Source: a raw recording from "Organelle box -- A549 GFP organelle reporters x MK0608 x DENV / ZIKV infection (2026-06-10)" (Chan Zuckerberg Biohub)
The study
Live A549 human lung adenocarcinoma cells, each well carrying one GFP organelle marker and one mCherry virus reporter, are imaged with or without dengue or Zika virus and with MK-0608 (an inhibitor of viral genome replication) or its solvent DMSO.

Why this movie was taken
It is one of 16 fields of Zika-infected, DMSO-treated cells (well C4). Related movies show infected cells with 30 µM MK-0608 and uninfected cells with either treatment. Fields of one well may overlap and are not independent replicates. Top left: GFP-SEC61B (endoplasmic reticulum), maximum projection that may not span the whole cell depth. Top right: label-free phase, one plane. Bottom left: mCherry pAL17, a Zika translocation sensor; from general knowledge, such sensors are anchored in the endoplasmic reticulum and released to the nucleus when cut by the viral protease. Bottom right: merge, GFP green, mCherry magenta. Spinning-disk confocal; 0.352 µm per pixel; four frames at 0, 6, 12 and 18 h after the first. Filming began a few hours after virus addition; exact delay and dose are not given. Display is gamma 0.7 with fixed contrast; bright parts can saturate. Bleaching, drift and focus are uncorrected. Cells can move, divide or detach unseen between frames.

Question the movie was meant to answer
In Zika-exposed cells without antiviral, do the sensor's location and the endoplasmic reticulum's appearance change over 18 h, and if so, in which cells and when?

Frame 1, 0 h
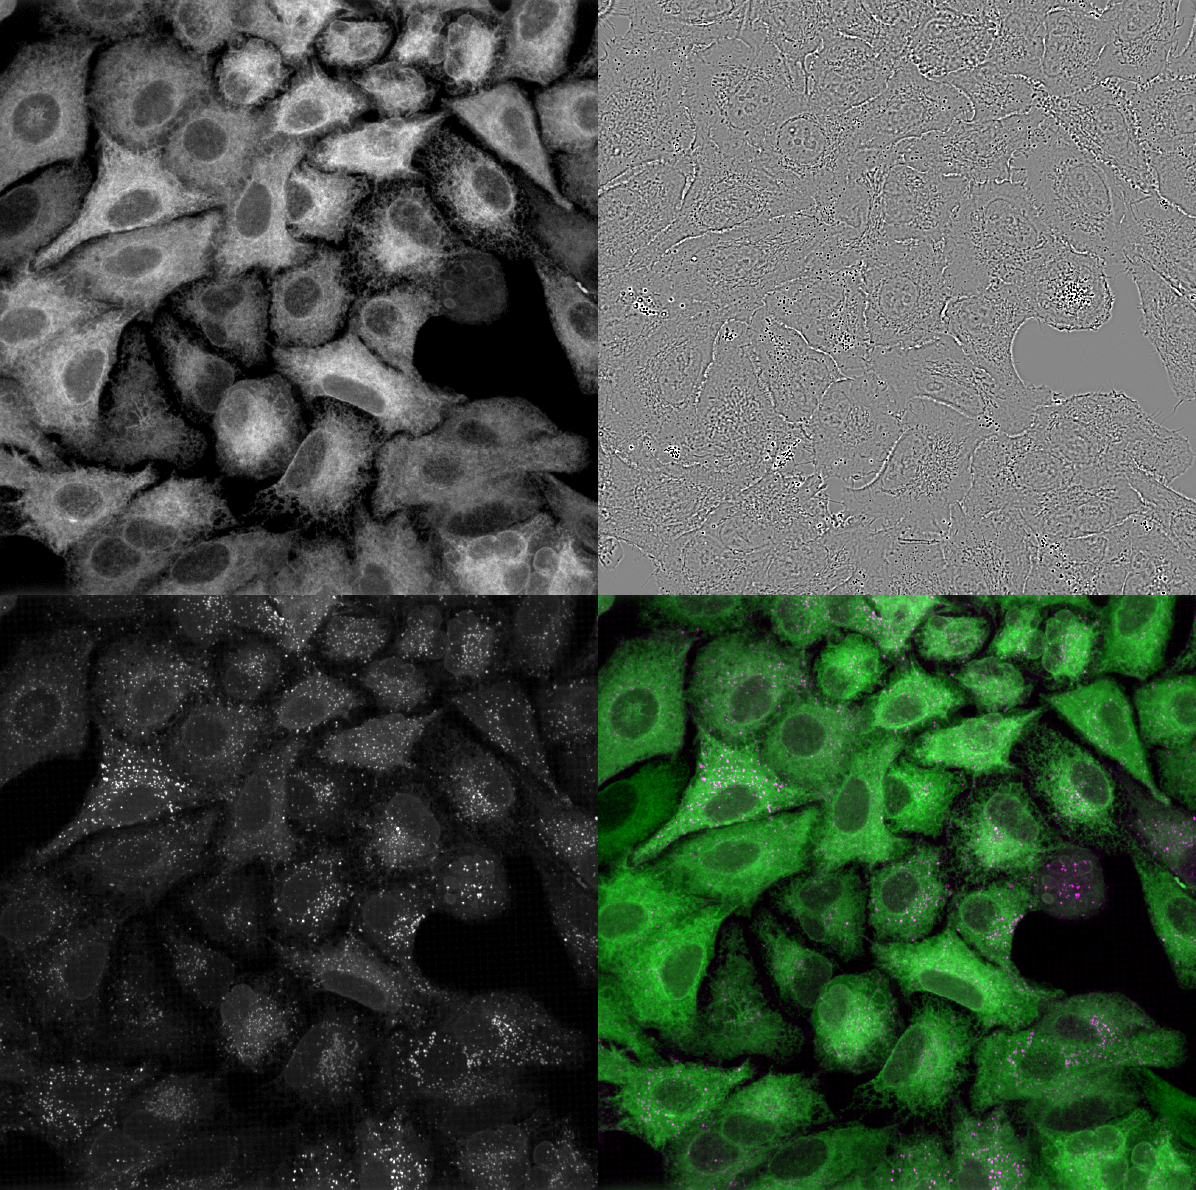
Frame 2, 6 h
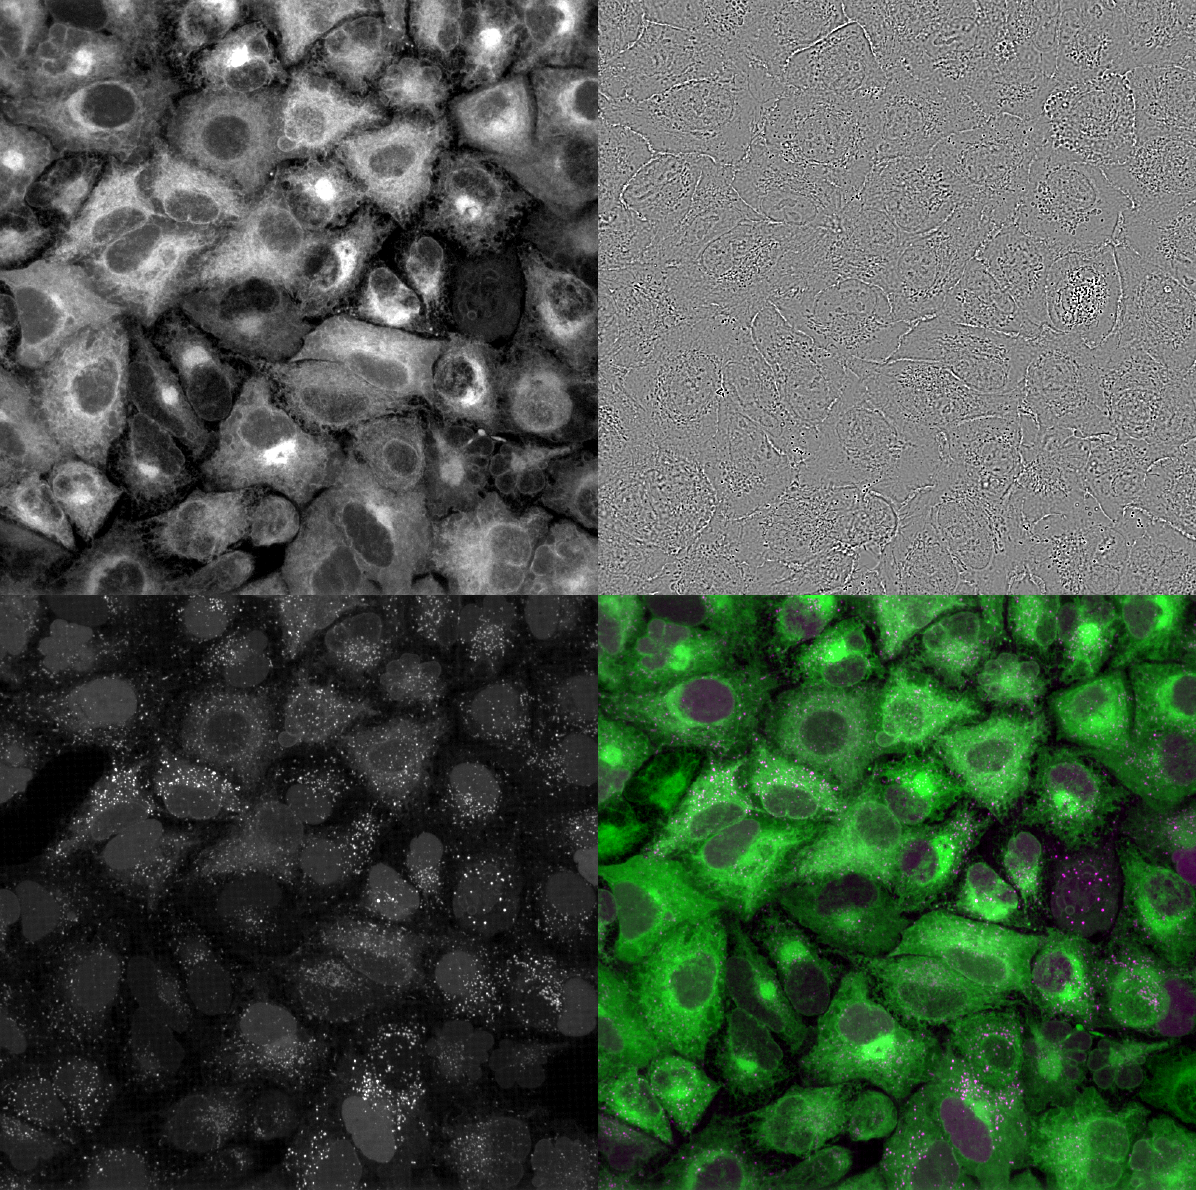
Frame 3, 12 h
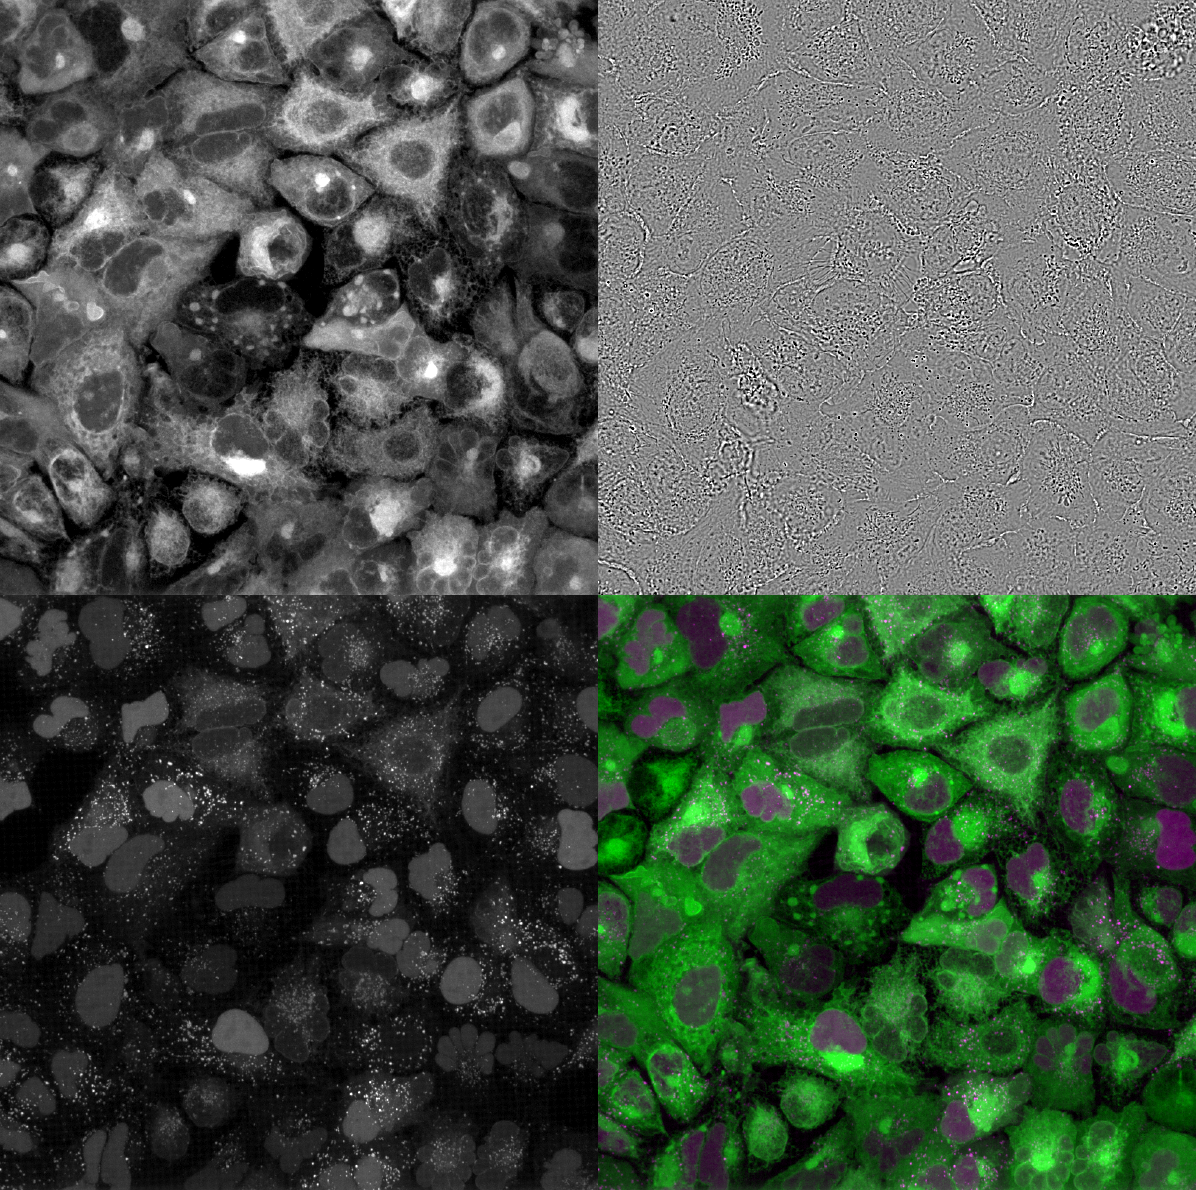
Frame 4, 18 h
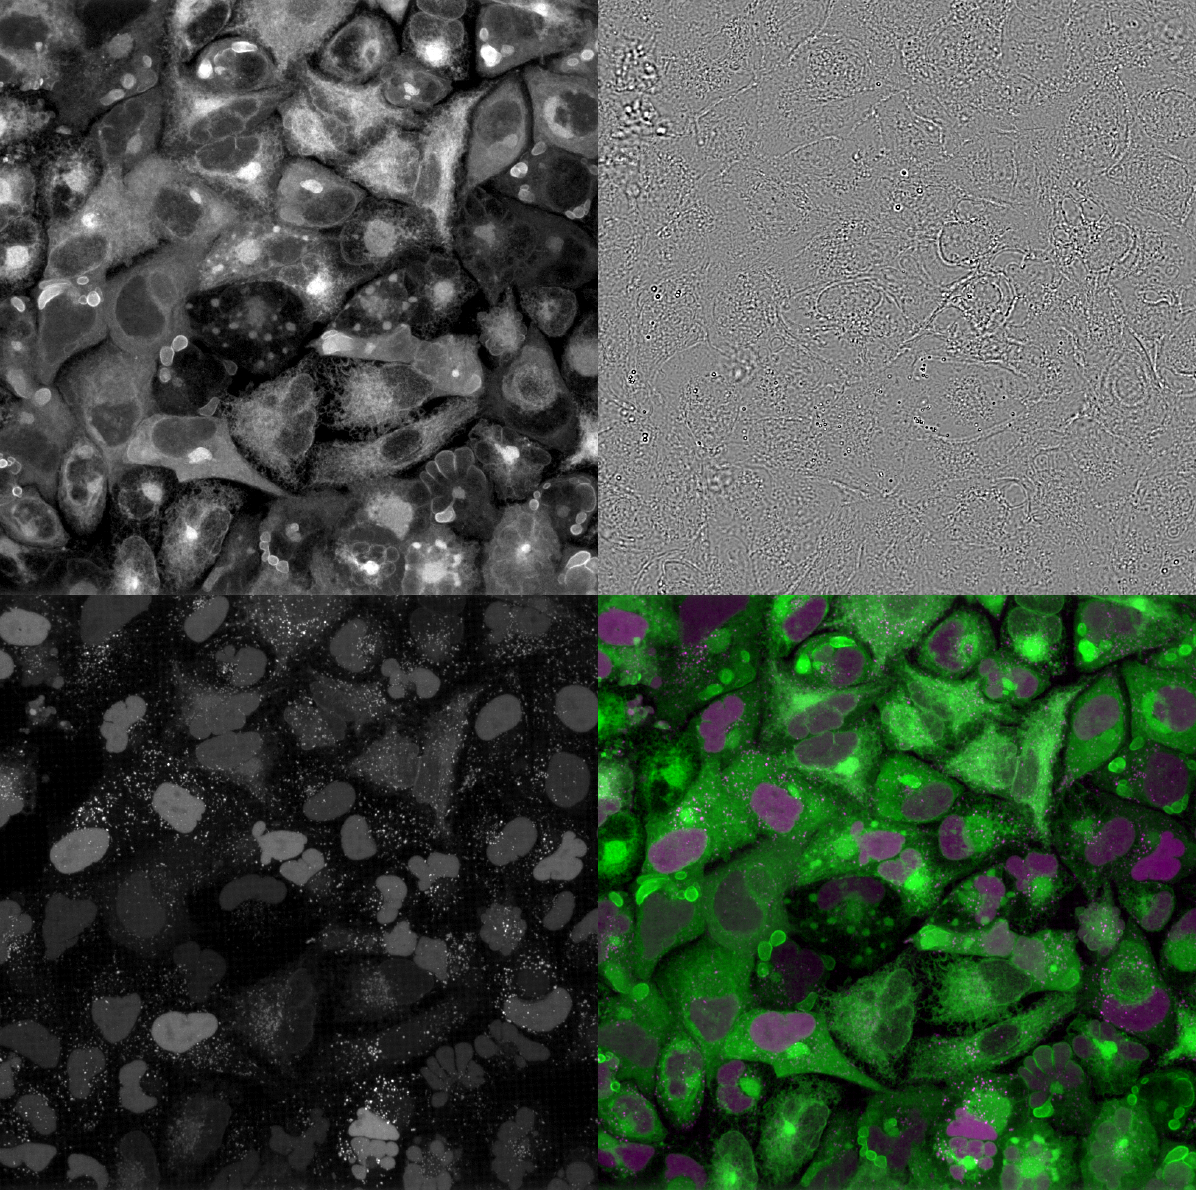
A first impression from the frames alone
Nuclei are folded into petals arranged around a central ER focus. SEC61B outlines nuclear envelopes divided into several rounded lobes that point outward from a small, dense ER focus, and by 18 h one nucleus looks like a flower with sharp clefts. In one late-responding cell, lobing deepened over the same interval as sensor release. Such radial geometry suggests, by inference, a force centred on the ER focus, such as centrosomal microtubules and dynein pulling on the envelope or membrane being drawn inward. That would couple the growing replication region to nuclear shape. Some lobed nuclei exist at 0 h and in uninfected wells, so earlier failed division producing micronucleus clusters remains a serious alternative.

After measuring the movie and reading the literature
Petal-lobed nuclei beside ER foci in Zika cells
In two of three Zika-exposed fields some nuclei are split into petal-like lobes beside a dense patch of endoplasmic reticulum, but lobed nuclei also occur at the start and without virus, and what forms them was not seen.

The deciding test cannot be run: no nucleus can be followed from smooth to petalled across 6 h gaps, and there is no DNA, lamin or tubulin label. What is shown is a shape, not its cause.

Some nuclei in this Zika-exposed field are split into rounded or elongated lobes beside a dense ER focus. The nuclear sensor fills the same lobes, so for the best examples they are nuclear compartments, not vacuoles. Nuclei with four or more lobes numbered 8 at 18 h in this field, 4 in a second Zika field and 0 in a third; there were 0 with MK-0608, and 3 and 0 in two uninfected fields. At 0 h the same fields had 4, 0, 1, 0, 1 and 1. Total nuclei were not counted, masking was imperfect and the infected fields share one well. A virus effect on frequency is therefore not established.

Two neighbouring petalled cells were measured. One sharpened (solidity 0.88 to 0.73), partly through outline error, and the other did not (0.77 to 0.77). The sharpening did not follow a rise in sensor, and the other cell's sensor rose without a shape change. Clefts pointed at the ER focus better than most nuclear points in 2 of 4 tests, one resting on two clefts; in the clearest flower they met nearer the nuclear centre than the focus. Strict radial geometry is not confirmed.

SEC61B is a maximum projection, possibly not of full depth. It could make stacked lobes look side by side, hide bridges between them, or place a focus at another depth inside a flower. It cannot tell one lobed nucleus from several touching ones. It is unlikely to have created the outer petals, which both channels show.

I favour, at about 50%, lobing mainly at mitotic exit with the viral ER mass filling and perhaps exaggerating it. Early lobing, lobing without virus and three adjacent sets support this. Against it, no such division was seen, adjacency was not compared with chance, two neighbours differ in brightness, and several nuclei changed shape later. Folding in interphase stays possible at about 28%; any pulling force is untested.

The nearest paper opened, PMC8699624, already reports a bean-shaped nucleus beside the Zika ER compartment. Microtubule-dependent many-lobed nuclei are known in infected neutrophils (PMC8019731). What may be new is only the many-petalled form in Zika-exposed A549 cells, not found in searches of open titles and abstracts. The record does not mention nuclear shape.

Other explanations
1) Infection folds interphase nuclei, by microtubules, dynein or drawn-in membrane: about 28%. For: sharpening of A; scalloped rosette at 18 h after a less scalloped outline near it at 12 h, and a smooth round nucleus at 6 h near the later C4_7 flower, identities uncertain; centrosome and microtubules lie in the Zika viroplasm. Against: 0 cells followed securely from smooth to petalled; B did not deepen; geometry favoured the focus in only 2 of 4 tests; C4_1 has strong foci but 0 such nuclei at 18 h; uninfected DMSO rose 1 to 3. No tubulin label or inhibitor, so the force is untested. 2) Infection-caused abnormal mitosis: about 12%. For: adjacency; centriolar foci and spindle misposition reported (PMC5303270 abstract). Against: normal bipolar spindles and cytokinesis in the few mitotic Zika cells of PMC8699624; lobed nuclei without virus. 3) Dying or fragmenting nuclei: about 5%. For: blebs and bright bodies at 18 h. Against: A keeps its nuclear sensor and envelope outline from 6 to 18 h. Remaining about 5%: unknown.

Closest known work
Nearest, PMC8699624 (opened at passages): Zika gathers ER into a juxtanuclear viroplasm associated with centrosome and microtubules, and the nucleus is typically a concave bean. Same: nucleus deformed beside ER mass. Left as new: several petals rather than one concavity, as a description only. PMC10754076 (opened at passages): Zika ER clusters converge perinuclearly, insensitive to nocodazole; no lobing in passages read. PMC8019731 (opened at passages): H. pylori gives neutrophils up to 19 lobes, needing microtubule dynamics and dynein; differs in cell type, pathogen and unchanged ER. PMC13288479 (opened at passages): Zika/West Nile vesicles cluster with aggresomes in A549; no lobing found with my words. PMC5303270 (opened, searched words no match; abstract): centriolar foci and spindle misposition. Not opened: PMC516025 (abstract), cytoskeleton and HL-60 lobulation; PMC3447744 (opening), HCMV kidney-shaped nucleus.

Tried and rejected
Whole-field sensor segmentation: outlines took in cytoplasm and puncta and missed flowers; its nominal trend (infected solidity higher at 18 h, i.e. opposite to more lobing) is therefore not used, for or against. Local outlines: rough only. Cleft convergence: inconclusive, 2 of 4. Search for a smooth nucleus becoming petalled: candidates only, each across an unseen 6 h gap. Increase with infection: C4_9 4 to 8 and C4_7 0 to 4, but C4_1 1 to 0 and uninfected DMSO 1 to 3: not established. No statistical test: one infected well, one reader, no nucleus denominator.

